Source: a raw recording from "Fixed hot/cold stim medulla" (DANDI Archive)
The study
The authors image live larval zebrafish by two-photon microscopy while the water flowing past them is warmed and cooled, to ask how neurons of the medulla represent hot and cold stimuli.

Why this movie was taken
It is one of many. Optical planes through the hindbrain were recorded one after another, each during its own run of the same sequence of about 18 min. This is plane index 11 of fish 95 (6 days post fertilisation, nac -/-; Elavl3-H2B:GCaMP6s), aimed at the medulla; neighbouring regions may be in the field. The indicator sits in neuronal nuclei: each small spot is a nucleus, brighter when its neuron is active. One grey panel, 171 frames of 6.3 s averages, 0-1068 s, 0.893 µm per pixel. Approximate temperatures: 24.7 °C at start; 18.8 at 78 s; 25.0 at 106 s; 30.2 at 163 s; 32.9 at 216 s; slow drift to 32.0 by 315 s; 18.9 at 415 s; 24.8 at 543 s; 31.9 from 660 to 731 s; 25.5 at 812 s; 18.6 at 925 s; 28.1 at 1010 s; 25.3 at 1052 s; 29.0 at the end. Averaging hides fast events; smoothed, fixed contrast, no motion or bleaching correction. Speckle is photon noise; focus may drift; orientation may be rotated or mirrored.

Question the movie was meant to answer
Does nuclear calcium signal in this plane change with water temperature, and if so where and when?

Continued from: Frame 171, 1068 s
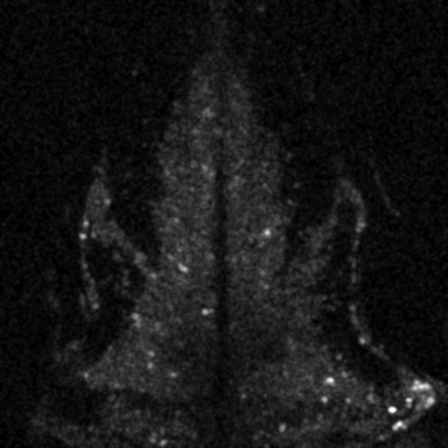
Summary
Temperature-sensitive sensory neurons are known to carry heat and cold signals into the hindbrain. There, sustained firing raises nuclear calcium, and H2B-GCaMP6s reports this over seconds. In this larva, neurons in both halves of the medulla and in the rostral, possibly cerebellar, fields became more active towards each cold low: about 44-82 s, 345-415 s and 880-930 s. Activity then declined over tens of seconds. After the first low the water was rewarming, but after the second and third (415-471 s and 930-967 s) it was held near 18.5 °C, so the signal fell by about a third and a fifth without any warming. This favours adaptation or sensitivity to falling temperature over a steady report of cold. The third cooling agrees: activity rose on the first steep part, quieted during the slow drift at 842-867 s and returned when steep cooling resumed.

Warming recruited no group securely. A flank group strengthened at a constant 25 °C and was lost on the hot plateau. One rostral cluster was bright on both hot plateaus (258 and 697-729 s), but in nearly the same imaging plane each time.

The brain also moved repeatedly through the plane, and its position largely followed temperature: outlines at similar temperatures match across cycles, such as 352 with 785 s and 377 with 817 s. Some apparent recruitment is therefore different cells entering focus, and medulla-wide flashes lasting one average (157, 207, 553, 584, 635 s) are probably mostly movement.

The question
The movie answers partly. Nuclear calcium rises with cooling in both medullary halves and the rostral fields, best seen at 57-82, 371-415 and 905-930 s, when the plane was steady and landmark nuclei stayed in place.

Comparing similar planes helps: few nuclei are bright at 867 s (24.2 °C) and modest numbers at 25 s (24.7 °C), but many are at 75 and 930 s (near 18.8 °C). Two other planes of this fish and one of another larva also peaked near the lows and declined in held cold, more slowly in the other larva.

Decline in constant cold argues against a direct temperature effect on GCaMP as the main cause, although some may contribute. It also points to cooling rate or adaptation, without separating these. Sparse warm-water frames lie in another plane, so they cannot show silencing by heat; 119 s, also sparse, was no warmer than the start.

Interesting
1. Presumed ganglion neurons inside one ear outline brightened together at 69-88, 484-496, 924-936 and 974 s, mostly on a steady plane. Water was falling, constant or only starting to warm, so vibration or self-motion is at least as likely as temperature. I am fairly sure of the events, but unsure of cell identity and cause: statoacoustic neurons are known to settle between ear and hindbrain (PMC4364372). Ganglion markers, fast volumetric imaging and separate thermal and mechanical stimuli would test this.

2. Medullary neurons lost signal at 415-440 and 930-967 s with the water held cold, pointing to adaptation or coding of temperature change. My confidence is fairly good, because it repeats, though tilt contributed. Ramps of different speeds and longer cold steps, with a calcium-insensitive nuclear label to correct for motion, would separate these.

3. A bright mid-medullary site in one half recurs at 0, 119, 440, 905 and 1068 s despite different planes. It could be a column of persistently active neurons or simply high expression. My confidence is low that these are the same cells. Depth stacks, that nuclear label and recordings of electrical activity during swimming could distinguish these.

